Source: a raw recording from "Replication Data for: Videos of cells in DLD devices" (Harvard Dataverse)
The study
The authors film human MDA-MB-231 breast cancer cells in suspension flowing through a deterministic lateral displacement (DLD) device, a post array designed to sort particles by size. The drawing is marked 'DC 16UM', inferred to mean a 16 µm critical diameter. The set of videos covers the array entrance, the array exit and three outlet reservoirs (large, intermediate, small); these are different places, not replicates, and may not be simultaneous.

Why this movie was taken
To record the collection reservoir labelled 'Small Cell Outlet' (field 2). No treatment or stimulus is recorded. Greyscale, transmitted light (inferred), with uneven illumination; brightness is not a reporter, and cell labelling is not recorded. Cells are dots a few pixels wide; large dark shapes are reservoir wall or probably debris or bubbles. The channel is inferred to enter from the left. 200 consecutive frames span 10 s of published playback (about 20 frames per second); real frame interval, duration and flow rate are unknown. About 6.5 µm per pixel; scale bar 500 µm. Cropped from a compressed, annotated MP4, with repeated frames removed, so cell size and real speed cannot be measured reliably.

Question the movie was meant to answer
What do the cells in the small-cell outlet reservoir do over the recording: how are they distributed, do they move, and does their number change?

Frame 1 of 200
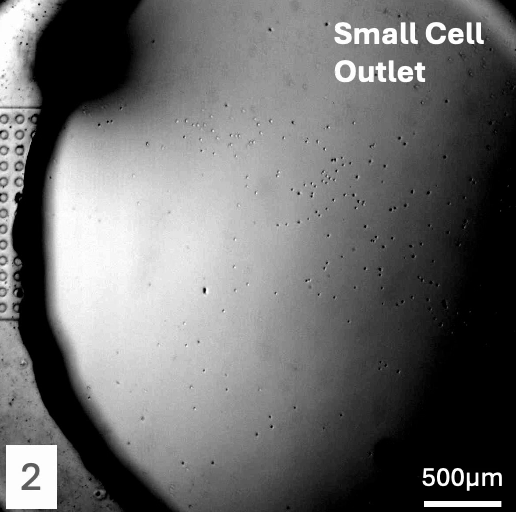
The system is a population of human MDA-MB-231 breast cancer cells held in suspension and sorted by size. These cells normally adhere, spread and crawl, but once detached they round up, and fluid drag and gravity then dominate where they go. In DLD devices generally, cells below the critical diameter (inferred here as 16 µm) move along with the flow between posts, whereas larger ones are displaced sideways at successive posts. Deformability also matters: in red blood cells, exit position tracks stiffness as well as size [PMC4213443]. The cells reaching this reservoir should therefore be the smaller fraction, although this frame cannot verify their size.

At the start, the reservoir already holds roughly two hundred scattered cells, mostly single, with a few close pairs or short rows. They are unevenly distributed: a loose band begins near the upper side of the post-lined channel's mouth and broadens into the far reservoir, while few lie directly in front of the rest of the mouth. The band probably traces the incoming stream spreading and slowing as the channel widens, though cells that settled earlier could leave the same pattern. Bright and dark cells probably differ in focal depth rather than in physiology. The coming frames will test whether the cells drift, rest on the floor or gain newcomers.

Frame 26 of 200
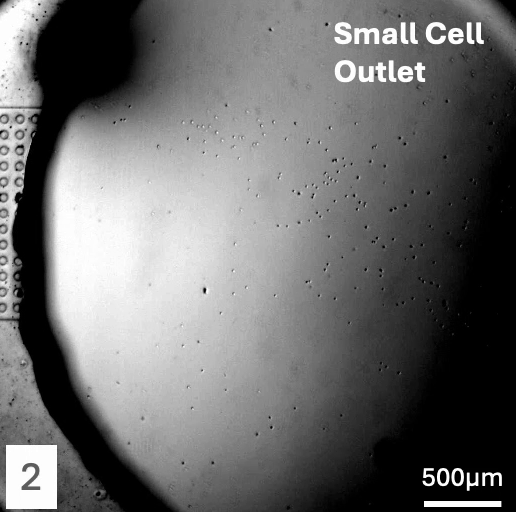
The cells near the channel mouth are being carried passively into the reservoir, so inflow continues. Cells in the upper band move inward together: the small group closest to the mouth advances steadily, its rear cell just beginning to close on the pair ahead, while cells farther along the band travel less than half as far and those in the distant reservoir scarcely shift. One cell, at the wall about a third of the way down the mouth when the recording opens, moves farther than any of them but slows progressively. This gradient fits fluid losing speed as it spreads from a confined channel, and supports the band as part of the incoming stream. Crawling would not move neighbours together or slow them by position.

At least one further cell emerges near the upper mouth, so the reservoir is gaining cells, though slowly against those already present. Several nearly stationary cells may have settled or sit in slow fluid; attachment cannot be judged. A few cells below the stream edge slightly back toward the mouth-side wall, which may reflect weak recirculation.

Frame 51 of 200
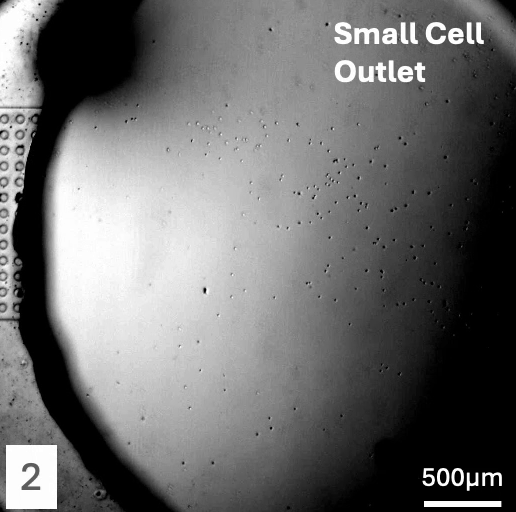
The stream keeps delivering cells into the reservoir, and this interval brings more of them. Two emerge in turn at the upper mouth, and a run of several more appears between there and a point about a third of the way down, so the count rises by at least six, still few against those present. Those moving fastest do so just inside the wall and then slow, but others emerging almost beside them creep from the start, so arrivals probably leave the channel at different depths. The small group ahead moves on together, the band cells beyond advance roughly half as far, and the distant cells barely shift.

One cell at the upper edge of the band stays put while its neighbours drift past, so it has probably settled on the floor or lies in slower fluid at another depth; this does not show active adhesion. Below the stream, several cells again creep back toward the mouth-side wall while others nearby hold still. That repeated reversal strengthens the case for weak recirculation beside the inflow, although slow convection could contribute.

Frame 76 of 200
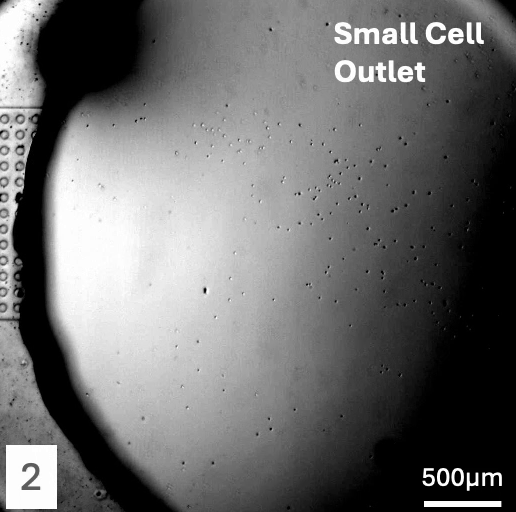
Cells are still being carried into the reservoir, and the latest arrivals show how the decelerating stream crowds them. Two cells emerge in quick succession about a third of the way down the mouth. They travel fast just inside the wall and slow continuously, and their gap narrows to roughly half because the trailing cell is still in faster fluid. This explains close spacing without attraction or adhesion, and may explain some of the pairs seen earlier. Another cell follows them, one emerges a little higher up, and at least two more appear near the upper mouth, so the reservoir gains at least six. The numbers are too small to show that delivery has sped up.

One darker newcomer at the upper mouth overtakes a paler cell close by, probably because they ride at different depths or on different streamlines. The band advances more slowly than the group nearest the mouth, while distant cells barely shift. Below the stream, several cells keep creeping wallward beside stationary neighbours, still consistent with weak recirculation.

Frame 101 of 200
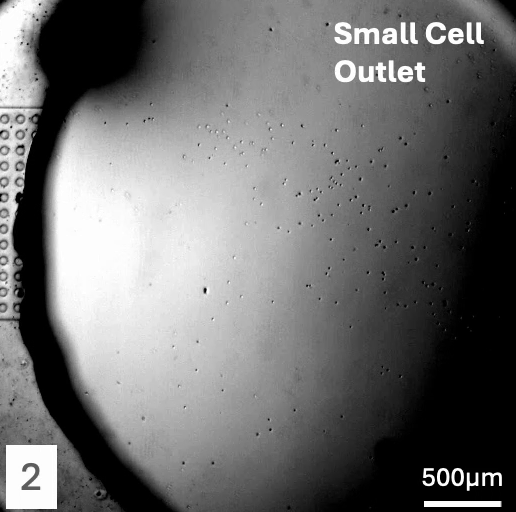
The inflow continues to sort cells by local fluid speed, packing them closer as it slows. In the stream that entered about a third of the way down the mouth, the trailing cell covers about half again the distance of the close pair ahead, roughly halving the gap. The pair now nearly overlaps in projection, but its cells may lie at different depths, so this is not evidence of contact. The same happens at the upper mouth: two single cells travel one and a half to two times as far as the small group ahead and close on it.

Below the stream, drift direction now changes with position. Cells nearest the stream move mainly away from it and slightly wallward, while those farther away move almost straight toward the wall. This turning pattern favours weak recirculation over a uniform drift, although some neighbours remain fixed, probably settled.

Delivery slackens but does not stop. A pale cell comes out of the wall's shadow between the upper edge and a third of the way down the mouth and creeps inward, another pale one appears at the upper mouth, and a faint one emerges lower, just past the middle. All are hard to see in the glare, so the visible count changes little.

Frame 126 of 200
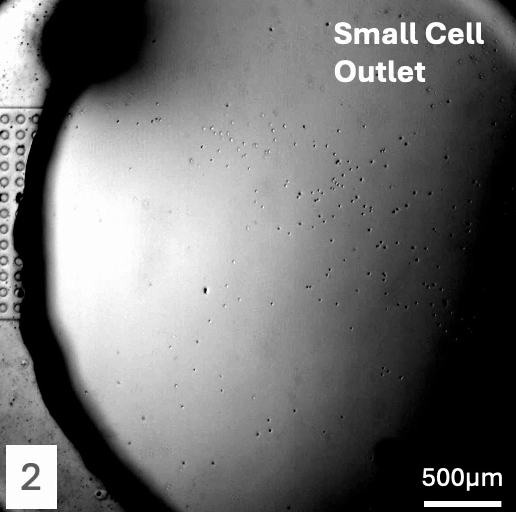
The stream is still bringing cells into the reservoir and spreading as it slows. At least three new cells clear the upper part of the mouth, raising the count slightly. Ahead of them, the two single cells noted earlier advance farther than the small group they follow, the rear one by more than half as much again, so all the gaps shrink. A cell that entered a little farther down the mouth is faster still, although it covers only about three fifths of its previous distance, showing that speed varies across the inflow as well as along it. In the stream below that, the trailing cell closes further on the near-overlapping pair; this needs no cell–cell attraction.

Below the stream, cells repeat the turn from moving away from it to moving wallward, while others among them stay fixed. A steady weak return flow with some settled cells remains the best explanation. Distant cells creep slowly and together, so new cells still collect mainly in the stream near the mouth.

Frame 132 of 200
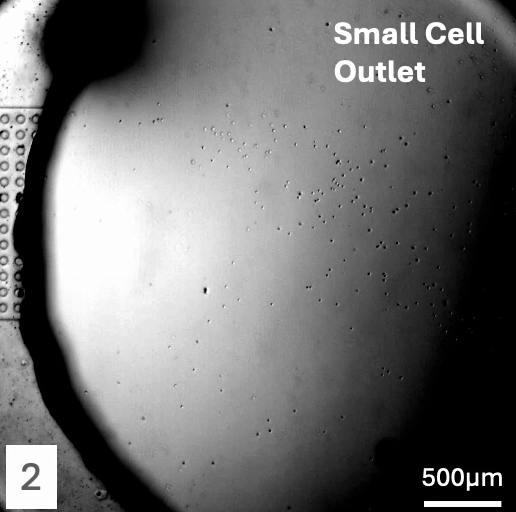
The cells keep riding the inflow. Over this short interval the clearest change is a new arrival: a dark cell comes into view at the inner edge of the wall, between the upper edge and middle of the mouth. It adds at most one to the count and has not yet moved far enough to show its speed.

One cell near the upper mouth advances about three times as far as the two single cells ahead, which in turn move about half as far again as the small group they follow. A cell lower in the inflow, at a similar distance into the reservoir to those singles, travels nearly twice as far as they do. Its speed therefore depends on its streamline or depth as well as on distance from the mouth, probably because it lies nearer the core of the stream.

Below the stream, a few cells edge wallward while others stay fixed, and distant cells barely shift, as before. The close pair that entered about a third of the way down the mouth is fading into the glare but is still moving inward.

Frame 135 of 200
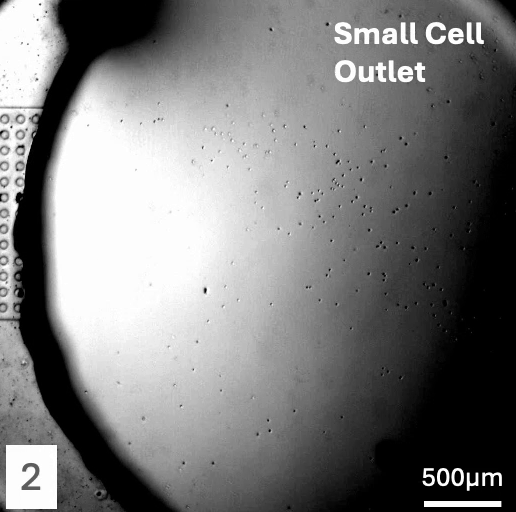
The inflow keeps carrying cells into the reservoir. The newcomer between the upper edge and middle of the mouth has moved inward, clear of the wall's dark edge, which confirms an arrival. It outpaces even the cell near the upper mouth, which itself covers more than twice the distance of the two single cells ahead; the small group beyond barely shifts. This fits drag from fluid that is fastest just inside the wall. The newcomer also changes from dark to pale as it moves onto a brighter background, so its contrast reflects local optics as well as any difference in depth, not a change of state.

The large dark shape by the upper wall draws back over the same interval, mostly in the last frame step, uncovering ground on both sides of the reservoir wall. It is probably a liquid surface or bubble lying over the rim. In that same step the free cells of the band and far reservoir check their drift and slip back by about a micrometre, while settled cells stay where they are. Probably the liquid is tugged as the surface moves, although a changed light path could shift the images of cells above the focal plane.

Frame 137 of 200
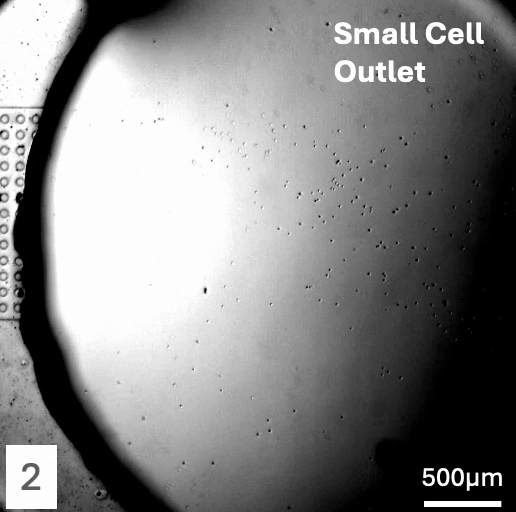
The slow drift of the free cells is interrupted while the dark shape at the upper wall pulls back sharply again in the last frame step. Across the band and far reservoir they stay stalled, now a few micrometres short of where steady drift would have put them and offset mainly toward the retreating shape. Below the stream, cells jog wallward at more than twice their usual pace. Settled cells do not move, including one beside the shape that has been fixed throughout, and the leading cells at the upper mouth advance as before. A shift shared by free cells but not by settled ones fits liquid drawn briefly toward the space the shape vacates, acting least on cells near the floor. Refraction through a moving liquid surface above the cells could add an apparent shift, and the movie cannot separate the two. Neither involves the cells' own activity.

The brighter background that follows makes several pale cells near the mouth fade, including one of the faster inflow cells. This is lost contrast, not evidence that cells left or lysed. I see no clear new arrival, and the distant cells hold their pattern.

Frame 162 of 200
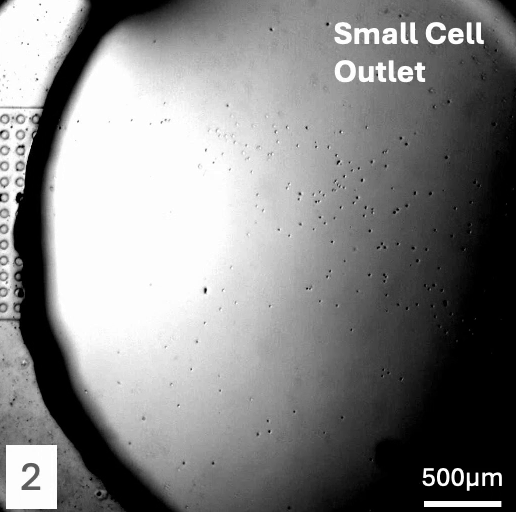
Cells reach the reservoir in an irregular trickle, and after one slow early arrival a small cluster comes through late in this interval. Four cells emerge almost together at separate points: a dark one at the upper mouth, a paler one just below it, and a close two about a third of the way down. A second dark cell follows at the upper mouth. With the early arrival, a slow cell that comes out between these two entry points, that adds at least six, few against those already present. Random spacing in a dilute suspension could produce such a burst; a pulse in the flow is less likely, since cells already inside do not speed up with it.

The first dark newcomer starts fast, slows within a few frames and closes on the singles ahead, as earlier arrivals did. The two lower arrivals move only about half as fast, so speed just inside the wall also varies, probably with depth or streamline. Similarly, a pale, ring-like cell at the band's near edge drifts about twice as far as a dark neighbour, which fits different depths.

The checked drift in the band and far reservoir resumes at its former pace once the dark shape is still. Below the stream, slight wallward creep continues beside fixed cells.

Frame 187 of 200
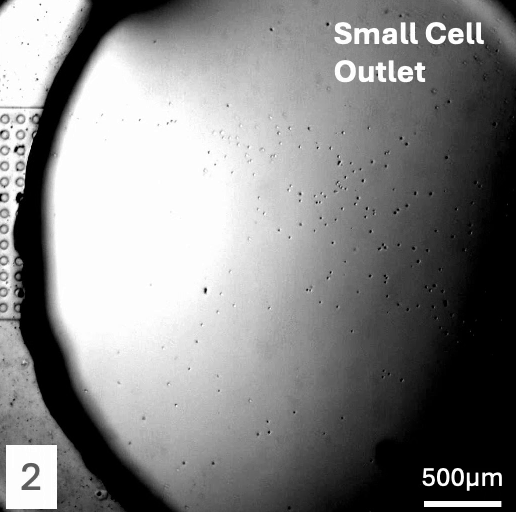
The inflow is still adding cells a few at a time, and it now carries a late arrival close behind the cell ahead. The second of the two dark cells at the upper mouth covers about one and a half times the distance of the first, roughly halving the gap between them, though they stay on separate streamlines. The first in turn moves about four times as far as the small leading group. This again fits drag in decelerating fluid without attraction between cells. Behind them a close pair enters and draws apart, and at least one more cell emerges lower, between the upper edge and a third of the way down the mouth: at least three newcomers.

Inside the channel, a dark object is swept in and lodges against a post within about a frame, extending dark material already stuck there, and it stays through the rest of the interval. At roughly 50 µm long and half as wide, it is too long for one rounded cell, so it is probably a clump or debris. Such retention could make delivery patchy, but no drop in arrivals shows that here.

Wallward creep continues, and distant cells keep their slow shared drift.

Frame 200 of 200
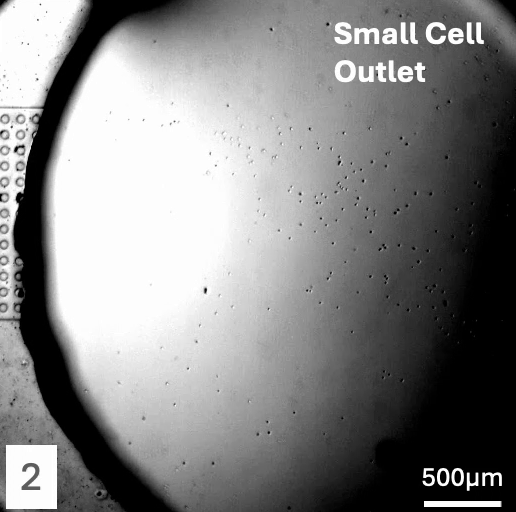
The recording ends with cells still riding a decelerating inflow. At the upper mouth, the rearmost cells travel about three times as far as the small leading group and close on those ahead. Near the previous lower arrival, which is slow and fades at the wall, a new dark cell emerges and moves into the reservoir several times faster than any cell farther in. Two cells leaving from nearly the same place at such different speeds probably lie at different depths. The dark object in the channel stays against its post, and this newcomer shows that delivery continues.

Below the stream, several cells still edge wallward while neighbours stay fixed, and the distant pattern barely changes.

Overall, the reservoir gains roughly thirty or more cells against the two hundred or so present initially, with no confirmed departures. Distant cells have drifted together by some 50 to 60 µm, curving round from the stream toward the side where others return to the wall, so the free cells trace one slow circulation. Their motion is explained by passive transport in that flow and probable settling, without crawling. Size, viability and firm adhesion remain untested.

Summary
The reservoir receives suspended MDA-MB-231 cells that the post array has steered into its small-cell outlet. It starts with roughly two hundred cells, mostly in a band that begins near the upper mouth and broadens into the far reservoir (frame 1). Inflow is visible by frame 26 and continues as an irregular trickle to the end, with bursts by frames 51, 76 and 162. Fluid drag carries most newcomers fast just inside the wall, then they slow as the stream spreads, so trailing cells close on those ahead. The small leading group itself slows, covering about half as much ground per frame after frame 132 as before frame 76, and its rear cell halves its distance to the pair ahead. Free cells trace one slow circulation: inward along the band, round through the far reservoir, and back toward the wall below the stream. Neighbours scattered among them stay fixed and have probably settled. When a dark shape over the rim retreats between frames 132 and 137, free cells stall and slip a few micrometres off course while settled ones do not; the former drift then resumes. Playback lasts 10 s, but real duration is unknown.

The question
The movie answers this partly. Cells are unevenly distributed throughout: dense in the band and far reservoir, sparse in front of most of the mouth (frames 1, 76 and 200). They move according to place: quickly inward near the mouth (the leading cells cover nearly 500 µm), slowly in the band, and by some 50 to 60 µm in the far reservoir, with wallward creep below the stream. About one in six of the cells that could be followed throughout stay fixed. Passive transport explains this motion. Cell number rises by roughly thirty or more; arrivals are clearest by frames 51, 76, 135, 162, 187 and 200, and no departure is confirmed. An exact count is not possible because pale cells fade into the glare, especially from frame 137, and far cells may be hidden in shadow. Real speeds, cell sizes and arrival rate remain unknown.

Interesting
1. Nearly all cells enter through the upper two fifths of the mouth, with almost none from the rest. In DLD devices generally, lateral exit position carries sorting information and, in red blood cells, tracks stiffness [PMC4213443], so size or deformability could differ by entry point; starting position or local flow could also explain it. I am confident of the pattern and unsure of the cause. Compare cell diameter and stiffness by exit lane, with rigid beads as a control.

2. Below the stream, some cells creep wallward while a close neighbour barely moves, and the brief disturbance near frame 135 shifts the first kind only. Settling is likely; early adhesion is only possible. Whether the disturbance was real flow or refraction is unresolved. Focus through the depth, then raise the flow stepwise on coated and non-adhesive floors.

3. A dark object lodges against a post at about frame 177, beside material already stuck there, and is still there at frame 200. A clump or debris could narrow the gap and alter later sorting. I am confident that it is retained, but not that it is cellular. Use nuclear and viability dyes at high magnification, and track cells passing that post.

